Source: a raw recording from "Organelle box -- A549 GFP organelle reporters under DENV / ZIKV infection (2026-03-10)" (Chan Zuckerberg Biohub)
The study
Live A549 human lung adenocarcinoma cells, each well carrying one GFP-tagged organelle marker (NPM1, H2BC21, ACTB, SLC3A2 or G3BP1), were imaged in 3D every 6 h on a spinning-disk confocal in two uninfected wells, one Dengue-virus well and one Zika-virus well per marker.

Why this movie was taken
It is one of 16 Zika fields (well D1) with the NPM1 marker, part of a systematic collection for comparing organelles across conditions; it was not chosen for an event. Left: GFP-NPM1, a nucleolus marker, as a maximum projection that may not span the full cell depth, gamma 0.7, brightest parts may saturate. Right: label-free phase of the same field, one plane. 0.353 µm per pixel. Only 4 frames, at 0, 6, 12 and 18 h after the first; filming began a few hours after virus addition, exact delay and dose not given. No channel shows which cells are infected. Cells may move, divide or detach unseen between frames. Display contrast is fixed; bleaching, drift and focus are uncorrected. Fields of one well may overlap and are not independent replicates.

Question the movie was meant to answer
Do the NPM1 signal, the nuclei or the cells' appearance and number change over 18 h in the Zika well, and does any change differ from uninfected or Dengue wells?

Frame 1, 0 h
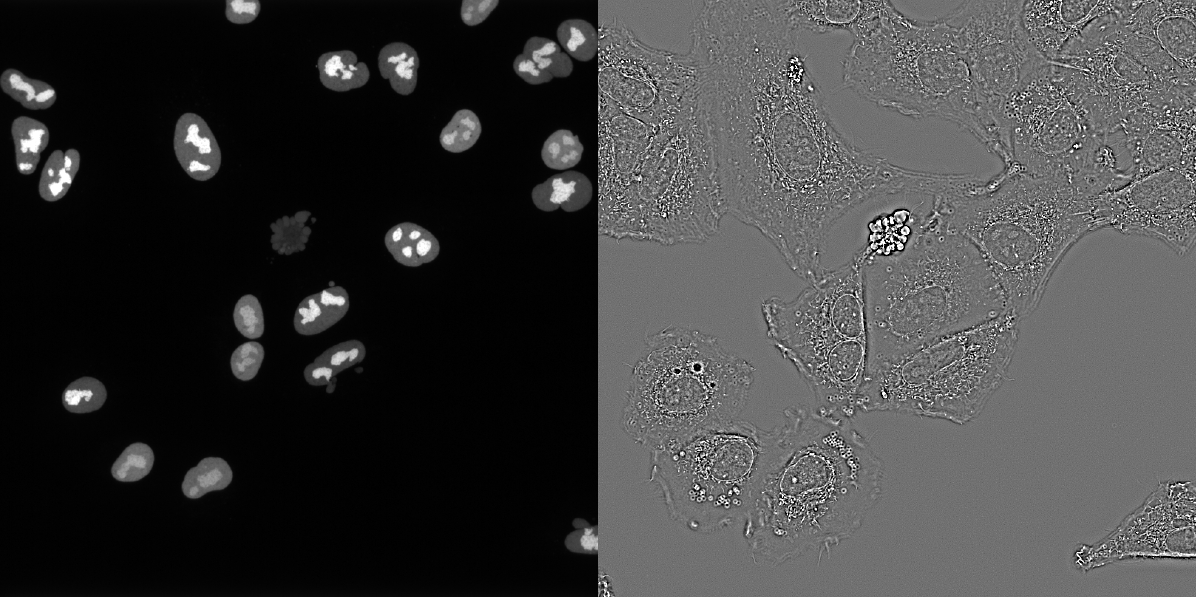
NPM1 is an abundant protein of the nucleolus's outer granular component, where it helps assemble ribosomal subunits. It is held there by weak, multivalent binding to rRNA and ribosomal proteins, while a mobile pool exchanges with the nucleoplasm. In other work, blocking rRNA synthesis rounds nucleoli or releases NPM1, so the marker can report nucleolar stress. Zika copies its RNA on ER membranes in the cytoplasm, but its capsid protein can enter nucleoli, and infected neural progenitors showed weaker nucleolar NPM1 (PMC5709411). The experiment asks whether infection reaches the nucleolus in these lung cells.

At this point most of the 22 or so nuclei keep NPM1 concentrated in large, irregular, often lobed nucleoli over a dimmer nucleoplasm, which fits active ribosome production. Several nuclei show weaker nucleolar enrichment, including a close pair of small ones that share one cell outline and so probably belong to a binucleate cell. Nuclei of this weaker kind also occur in the uninfected wells, so uneven reporter expression is a likelier cause than Zika. Small NPM1-containing buds or fragments beside a few nuclei suggest nuclear blebbing or micronuclei. Most cells are flat and spread, with open substrate between them, and some hold conspicuous vesicles. One cell has collapsed into a cluster of blebs with faint, diffuse NPM1, probably apoptotic. Nothing shows whether Zika caused this, since infection is unmarked and filming began after virus addition.

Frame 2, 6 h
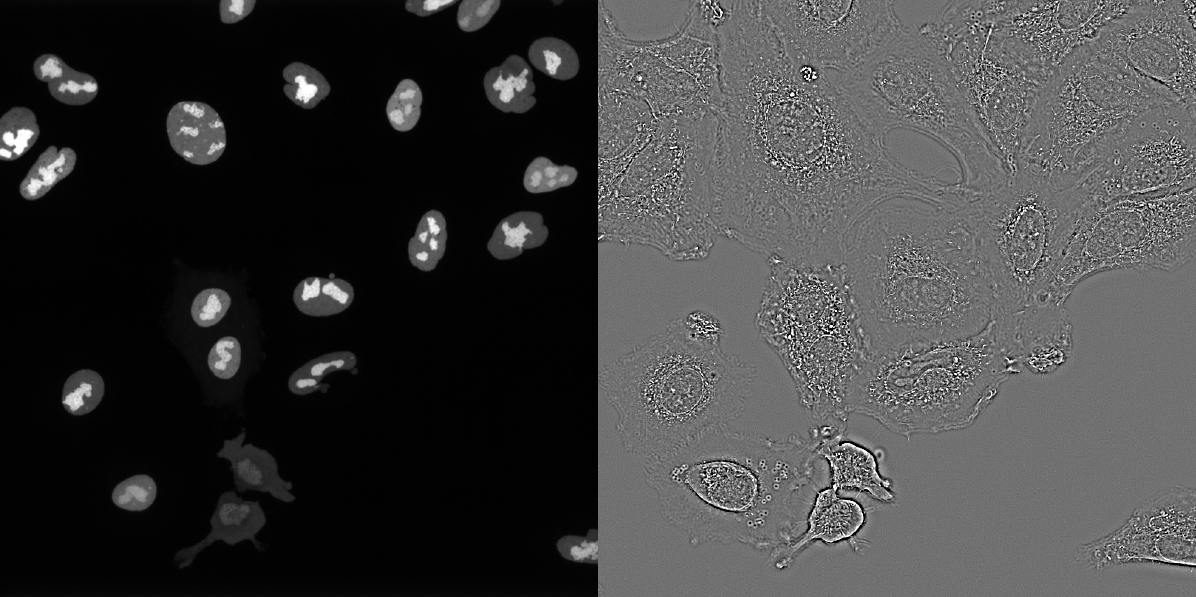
One cell has probably divided. Where a single flat cell with a dim nucleus lay at the lower edge of the group, two compact cells now sit side by side, with NPM1 spread through their cytoplasm and only faintly enriched in nuclei. In other work, NPM1 leaves the nucleolus at mitosis and is reimported in telophase and early G1, so these are most likely new daughters; uninfected wells contain very similar pairs, so this needs no virus.

The largest nucleus has grown by about a quarter, from roughly 305 to 390 µm², and rounded up, and its two big nucleoli have split into scattered patches and specks. Its total NPM1 signal did not fall, so NPM1 has been redistributed inside the nucleus rather than lost. This could be nucleolar disassembly in prophase or nucleolar stress; its cell is still spread.

In the binucleate cell the two nuclei have moved slightly apart, their nucleoli hold NPM1 more strongly, and a faint NPM1 haze now fills the cytoplasm, which had none at 0 h. A partial nuclear leak or a thicker cell could explain the haze. The blebbed cell is gone, probably detached. Elsewhere nucleoli stay irregular and bright, and nuclear buds persist, so there is no field-wide NPM1 release to suggest a Zika effect.

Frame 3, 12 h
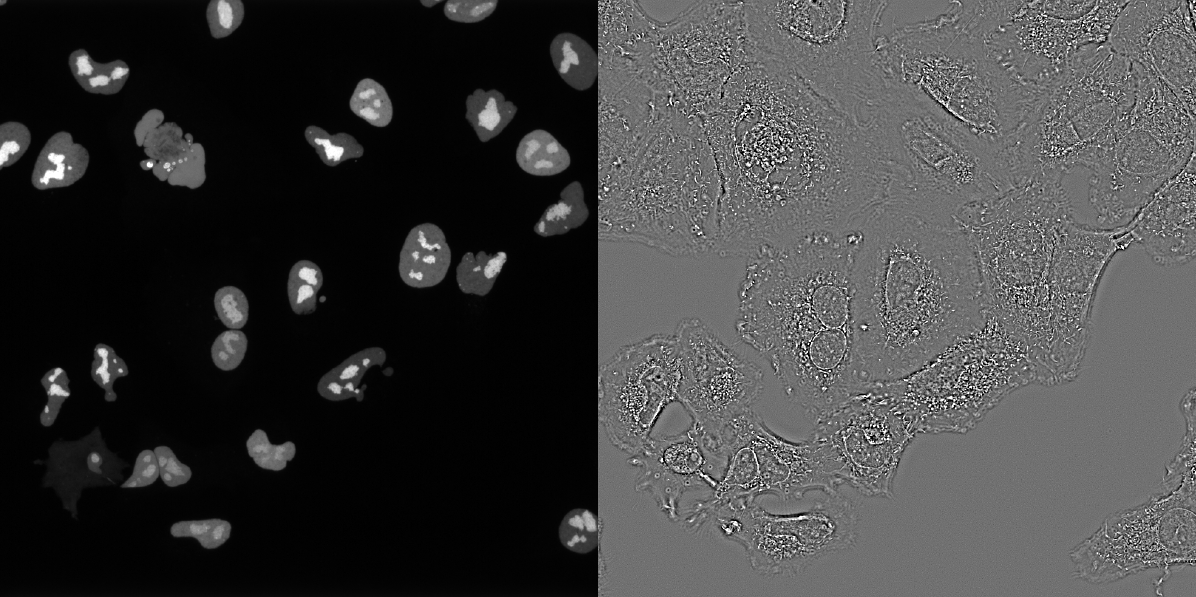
The largest nucleus has become a cluster of lobes, spanning about 470 µm², without its cell visibly dividing. Its scattered nucleoli are gone: NPM1 fills the outer lobes evenly, with a row of bright specks near their junction. The lobes surround a dimmer centre where a granular, vesicle-filled mass sits. Failed mitosis, with envelopes re-forming around separate chromosome groups, could give this picture; infection has produced multipolar spindles in HeLa cells (PMC5303270). Severe nuclear stress remains possible.

More than half of the other nuclei are now indented, scalloped or bent, against very few at the start, yet most keep compact, irregular nucleoli, so nuclear shape has changed more than NPM1 retention. Several are concave toward a dense granular mass of cytoplasm. In other work, Zika gathers ER into perinuclear replication compartments of 50–300 µm² from about 16 h after infection (PMC10754076), so such a mass may press on the nucleus; crowded organelles or cell movement could do the same.

Nuclei at the lower edge have increased from four to seven. One bright, flat cell there has been replaced by two neighbours with smaller bright nuclei, probably daughters. A dim cell with cytoplasmic NPM1 has a small nucleus that sends a thin NPM1-containing strand toward the tapered tip of a neighbour's nucleus, and a thick bridge joins the two cells, suggesting a chromatin bridge left by incomplete division. The compact pair has probably respread, but identities cannot be traced across 6 h.

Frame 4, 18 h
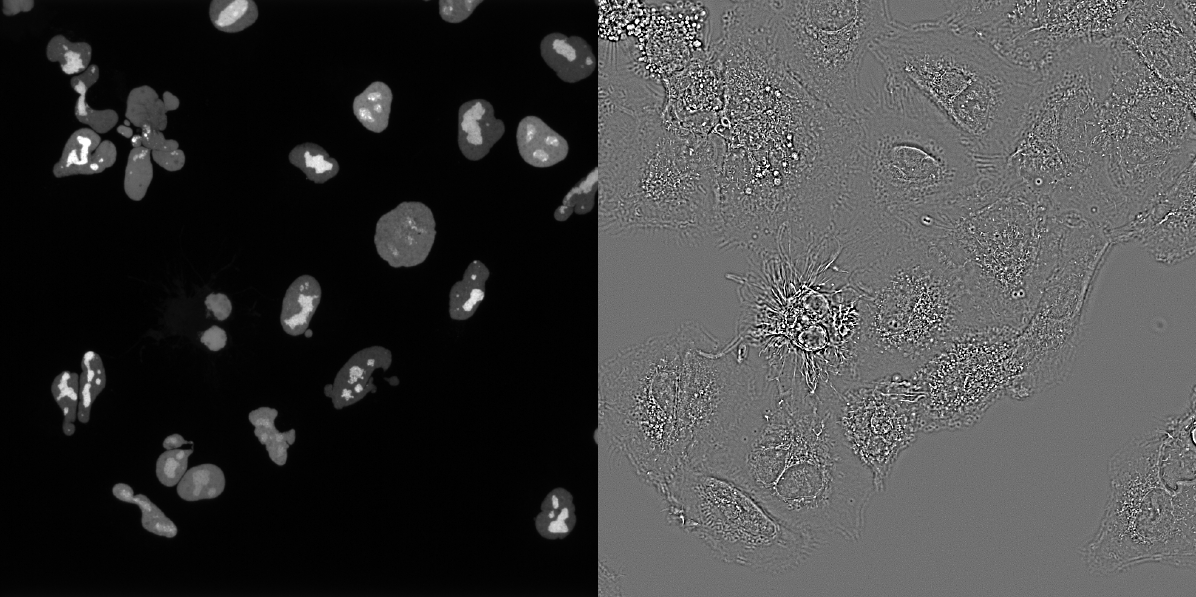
The binucleate cell is probably dying. It has pulled in, leaving radiating retraction fibres, and both nuclei have shrunk to about half their area, from roughly 150 to 75 µm², losing distinct nucleoli and more than half of their NPM1 signal, with a faint cytoplasmic haze. Mitotic rounding also leaves such fibres, but nuclear shrinkage favours death.

The multilobed nucleus has spread into more separate lobes, still without normal nucleoli, only clustered NPM1 specks, though its total NPM1 signal has hardly changed. Cells usually rebuild nucleoli within a few hours of mitosis, so simple recovery from failed division now looks less likely; lobes lacking rDNA or lasting nucleolar stress could explain it. Large refractile vesicles now crowd its cytoplasm and pack the cells toward the adjacent corner. Vesicle-rich cells also occur in the Dengue well, so this may be general stress rather than a Zika sign.

A second large nucleus has swelled to about 410 µm², rounded, and dispersed its nucleoli into faint patches without losing NPM1 overall, while its cell stays spread, again fitting prophase or nucleolar stress. Some nuclei are deeply constricted; one curves around a granular mass, its nucleolus stretched through a narrow neck, yet most retain NPM1. The dim, tethered cell is no longer visible; a small nucleus joined by NPM1 threads to its neighbour is probably its remnant, so the bridge was not cleanly cut. Nucleolar loss remains cell by cell, and with infection unmarked Zika cannot be assigned as its cause.

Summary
NPM1 concentrates in the nucleolus's outer granular component, where ribosomal subunits are assembled, so its distribution reports nucleolar organisation. Zika replicates in the cytoplasm, but capsid entry or host stress could disturb it. At 0 h most cells had bright, irregular nucleoli, fitting active ribosome production, and one cell had collapsed into blebs, probably by apoptosis. By 6 h that cell had gone, two compact probable daughters carried cytoplasmic NPM1, and the largest nucleus had enlarged and rounded with scattered nucleoli. By 12 h that nucleus had become multilobed without normal nucleoli, around a granular mass, after failed mitosis or severe stress; more than half of the others were indented but kept their nucleoli, and one small nucleus was tethered to a neighbour by an NPM1-containing strand. By 18 h the lobes had separated further amid refractile vesicles, a second large nucleus had swelled and dispersed its nucleoli, and a binucleate cell had retracted with nuclei half their former area, probably dying. Most cells stayed spread with nucleolar NPM1, so losses were cell by cell.

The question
NPM1 changed in individual cells: the multilobed nucleus (6–18 h), the second large nucleus (18 h) and the binucleate cell (18 h). In the two large nuclei NPM1 was redistributed rather than lost. Nuclear shape changed more widely: clearly indented nuclei rose from 1 of 17 at 0 h to 11 of 19 at 12 h and nearly half at 18 h. Visible nuclei rose from about 22 to 26 by 12 h, then held, so the field shows no net cell loss.
Compared with other wells, the shape change looks stronger under Zika. A second field of the same Zika well also peaked at 12 h (10 of 15) and fell to 4 of 15 at 18 h. Three fields from two uninfected wells stayed near one in five (10 of 50 at 12 h, 8 of 51 at 18 h), and one Dengue field had none at either time. Uninfected nuclei could be lobed too, and the Dengue field had a lobed nuclear cluster, but these kept nucleoli; no nucleus like the two large ones was seen there. Nuclei increased less here than in those fields (about 1.4- to 2-fold), although this field began more crowded. One Zika well, few fields and no infection marker mean this is a lead, not proof of a viral effect.

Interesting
1. Two large nuclei enlarged and rounded as their nucleoli dispersed (6 h; 18 h), and the first then turned multilobed. Both may be entering a faulty mitosis, though only one outcome was seen. Moderate confidence for the first, low for the second. Image every 5–10 min with a DNA dye and a lamin marker, plus Zika antigen staining.

2. Nuclei became indented or constricted at 12–18 h, several around granular cytoplasmic masses and one with its nucleolus drawn through a narrow neck, yet they retained NPM1. Zika's perinuclear replication compartments (PMC10754076), crowded organelles or cytoskeletal force might press on them. The deformation is fairly sure, its cause unknown. Compare blinded shape scores across replicate wells, stain lamin, ER and viral dsRNA, and perturb actin or microtubules.

3. The binucleate cell had a cytoplasmic NPM1 haze at 6 h, little at 0 or 12 h, then a faint haze as it collapsed at 18 h. A transient nuclear leak may have preceded death, though altered focus or cell thickness could also explain it. Low confidence. Test with an NLS reporter, a caspase sensor and full-depth imaging.

